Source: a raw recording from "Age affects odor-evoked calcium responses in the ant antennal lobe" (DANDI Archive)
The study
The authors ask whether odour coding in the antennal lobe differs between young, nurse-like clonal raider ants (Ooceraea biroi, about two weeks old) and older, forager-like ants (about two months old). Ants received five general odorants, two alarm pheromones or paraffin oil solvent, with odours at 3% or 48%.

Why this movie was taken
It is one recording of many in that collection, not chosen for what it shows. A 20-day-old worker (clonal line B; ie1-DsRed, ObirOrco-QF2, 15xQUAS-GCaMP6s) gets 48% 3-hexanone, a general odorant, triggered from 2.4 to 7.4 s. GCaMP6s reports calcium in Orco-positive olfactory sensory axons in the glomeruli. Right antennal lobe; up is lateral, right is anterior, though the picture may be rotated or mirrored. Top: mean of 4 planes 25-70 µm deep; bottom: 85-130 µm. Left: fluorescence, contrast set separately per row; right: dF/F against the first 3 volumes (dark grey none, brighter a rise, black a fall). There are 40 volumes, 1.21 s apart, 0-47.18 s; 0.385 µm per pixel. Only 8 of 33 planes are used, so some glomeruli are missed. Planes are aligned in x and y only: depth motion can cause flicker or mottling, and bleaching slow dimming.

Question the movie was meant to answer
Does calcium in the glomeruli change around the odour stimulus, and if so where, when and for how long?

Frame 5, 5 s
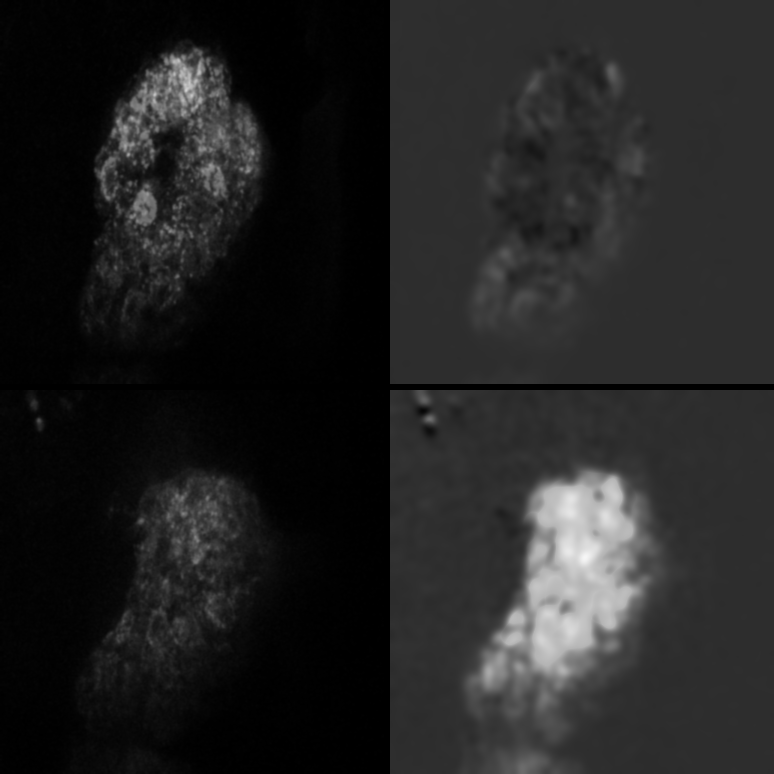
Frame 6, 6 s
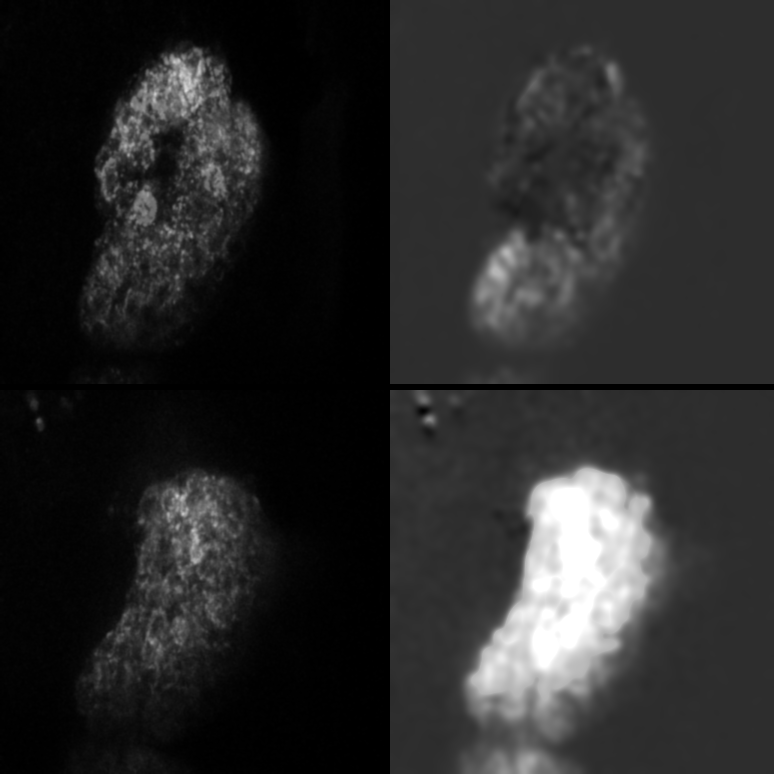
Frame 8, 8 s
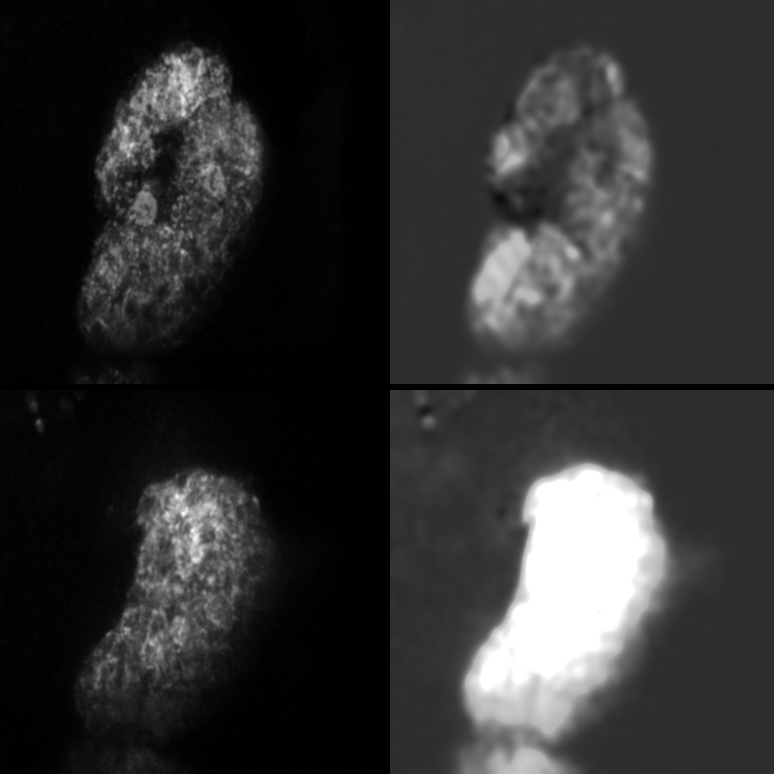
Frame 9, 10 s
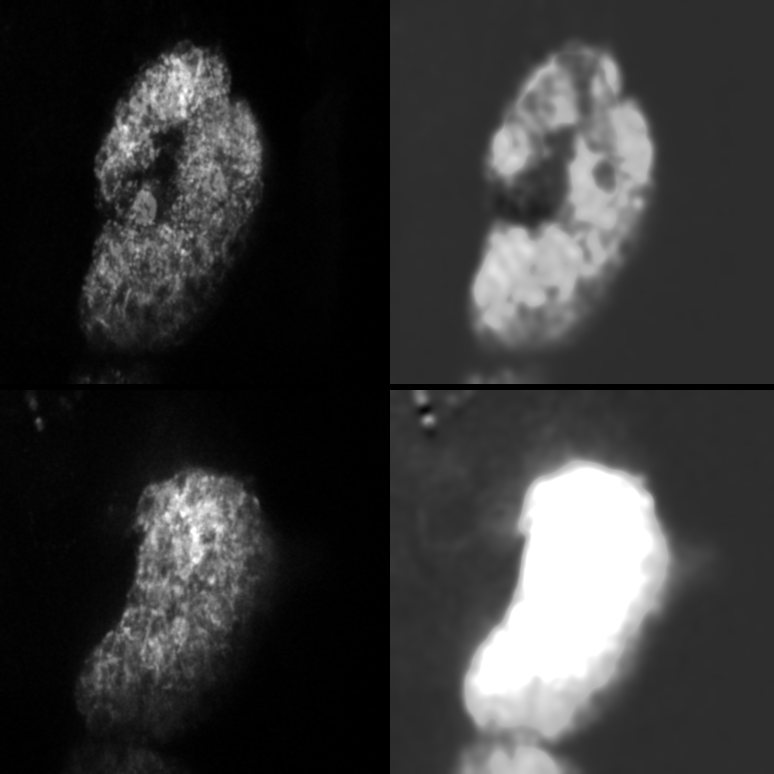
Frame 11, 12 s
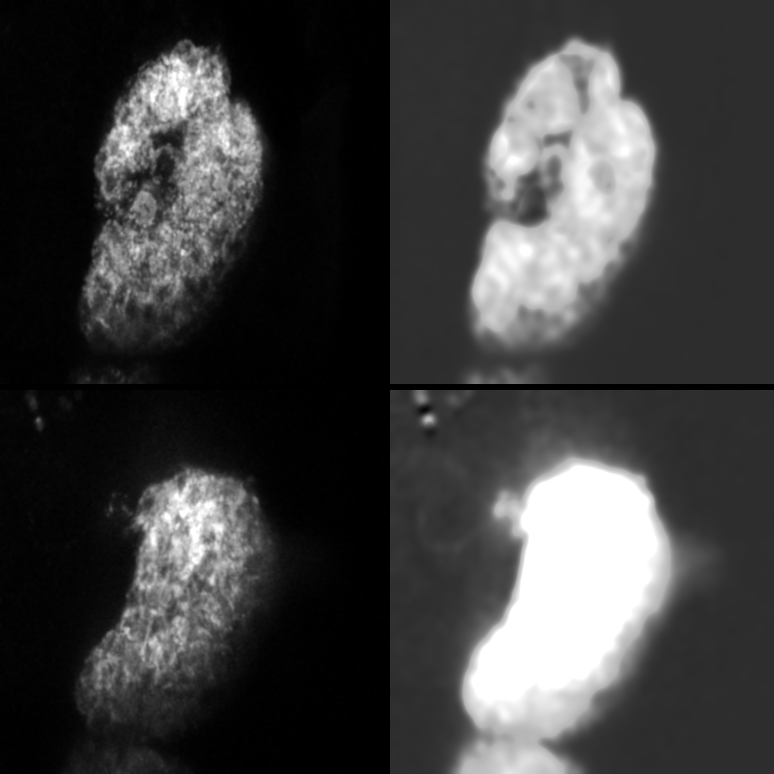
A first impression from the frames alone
The two clearest first-responding deep glomeruli both sit where early recovery gaps later open. Seen: at 3.6 s two deep units stand out, the ring and an anterolateral spot. The notch that opens from about 30 s lies at the ring. A grey patch that opens from about 38-39 s lies, by eye, at the anterolateral spot; the notes linked early onset to early recovery only for the ring. Inference: sensitive receptors may drive a fast, adapting response that ends first, although lingering odour would be expected to keep the most sensitive receptors active longest. Desensitisation, presynaptic inhibition or fast calcium clearance in these channels could explain this. Display clipping is a confound: any unit with a low peak falls below white first.

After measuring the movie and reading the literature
Early-responding spots grey first, partly from smaller peaks
In one recording of one ant smelling a strong odour, the two brain spots that lit up first also looked grey early, but both had unusually small peaks, only one of the two truly faded faster, and the pairing failed in both of the same ant's other recordings.

Tests that the biological claim needs could not be run: no single raw planes, glomerulus segmentation, 3% trials or manipulation of adaptation or inhibition. The test that could be run, repetition in the same ant, came out against it: 0 of 2.

The sighting is accurate. At 3.6 s a ring-shaped unit and an anterolateral spot brighten first in the deep lobe; raw fluorescence is up 19% and 21% while their surrounds are nearly flat. Both turn grey while neighbours are still white.

White means dF/F above 2.5, and the lobe peaks near 8, so decay stays hidden until late. I rebuilt dF/F from the almost unclipped fluorescence. Both spots have low peaks (1st and 7th percentile of random disks) and so cross the ceiling early. Across 90 tiles crossing time follows peak (rho 0.75), but also true persistence (0.69). Low peak explains most of the anterolateral gap, whose normalised decay is ordinary (29th percentile), and about half of the ring's. The ring does decay faster here, keeping 18% of its peak against 32% for the lobe. Of five early spots, two are fast (0th, 6th), three are not (17th, 29th, 66th). Of the eight earliest tiles six persist little, though most of these eight have low peaks too.

After correcting an 11 px shift, the repeat 3-hexanone trial shows the anterolateral spot first again, lowish at the end (17th) but with ordinary half-decay (60th); the ring is fairly early and fades normally (59th). With isopropanol the anterolateral spot is late and persistent (95th), and the ring is low late (4th) without being among the first.

A weak trend remains in the deep layer: tiles with a larger relative rise by frame 5 persist less, after controls (partial r -0.17 to -0.29; 5 of 5 movies by sign, 3 of 5 below p 0.05; three ants). The frame-4 rise does not show it, and the shallow layer does not confirm it.

Processing could contribute. The ceiling makes low-peak units grey first. Planes are scanned in turn and four are averaged, so a later-scanned unit could look early by about 0.3 s. Depth motion is uncorrected.

The nearest opened paper, on flies, already links fast onset with adaptation across receptor types. The source paper relates no onset to decay. Verdict: a real sighting, mostly low peaks under a display ceiling, with one named unit truly faster in one trial; cause untested.

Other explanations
1. Fast-adapting or presynaptically inhibited channel at the ring (about 15%). For: lowest normalised persistence in this trial; its surround keeps 0.27 of peak against 0.18; in isopropanol it is low late again (4th percentile, half-decay 27th). Against: in the repeat of the same odour its late/peak is at the 59th and half-decay at the 60th percentile. No mechanism was tested. 
2. Scan order, depth or averaging (about 15%). Planes are scanned in sequence: from 85 to 130 um is 9 of 33 planes, about 0.33 s, while the lobe goes from +1% to +91% between frames 4 and 5. A unit in a later-scanned plane could look early (inference). This alone would not speed decay. Depth motion is uncorrected; black patches appear late in same-ant movies. Against for the anterolateral spot: early in 3-hexanone (98th percentile) but late in isopropanol (22nd). 
3. Coincidence of two sites picked after the fact (about 5%). For: the frame-4 rise has no link with late/peak after controls here (r -0.01, p 0.91). 
4. Sensitive receptors stay active longest under lingering odour: not seen as a general rule, and odour at the antenna was not measured.

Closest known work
Nearest: PMC3499765 (opened, passages). Drosophila neurons with OR receptors respond faster and adapt to long stimuli at higher dose, while IR neurons do not adapt. Same: fast onset goes with adaptation across receptor types. Differs: spikes, stimuli of 2 s or less, no glomerular map; the labelled axons here are all Orco-positive. Left as new: only a weak, unconfirmed version among tiles of an ant antennal lobe. 
PMC11265976 (opened): same data; one age effect on PGb decay; no onset-decay relation. 
PMC4994068 (opened, passages): presynaptic GABA receptors sharpen offset in fly axon terminals, a candidate mechanism; voltage, DM2 and DM1, no latency comparison. 
PMC3226658 (opened, passages): adaptation of axon-terminal calcium over repeated 5 s odours, a different timescale. 
PMC3474990 (opened, passages): honeybee; slower decay at high concentration; says 5 Hz is too slow for latency. 
PMC3240484 (not opened, abstract only): glomerulus-specific latencies and durations of olfactory input.

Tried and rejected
Could not be run: single raw planes with known scan order, glomerulus segmentation, 3% trials, paraffin control, odour concentration at the antenna, any block of inhibition. 
Rejected: superpixels gave 10-32 large regions, not glomeruli, so 16 px tiles and random disks were used. Same-ant comparisons at unshifted coordinates (and the 8 px search in 32) were replaced by registered ones. 
Measurements against a real latency-decay link: frame-4 rise against late/peak with controls is -0.01, -0.21, 0.00, -0.06, +0.20 in main, repeat, isopropanol and the two other ants. Relative frame-5 rise against half-decay is +0.09 in isopropanol. In the shallow layer the frame-5 link is not significant in main (-0.10) or one other ant (-0.07), and reverses in two same-ant movies (+0.27, +0.82) with only 14-17 tiles. Eight tests per movie and layer were run without correction.

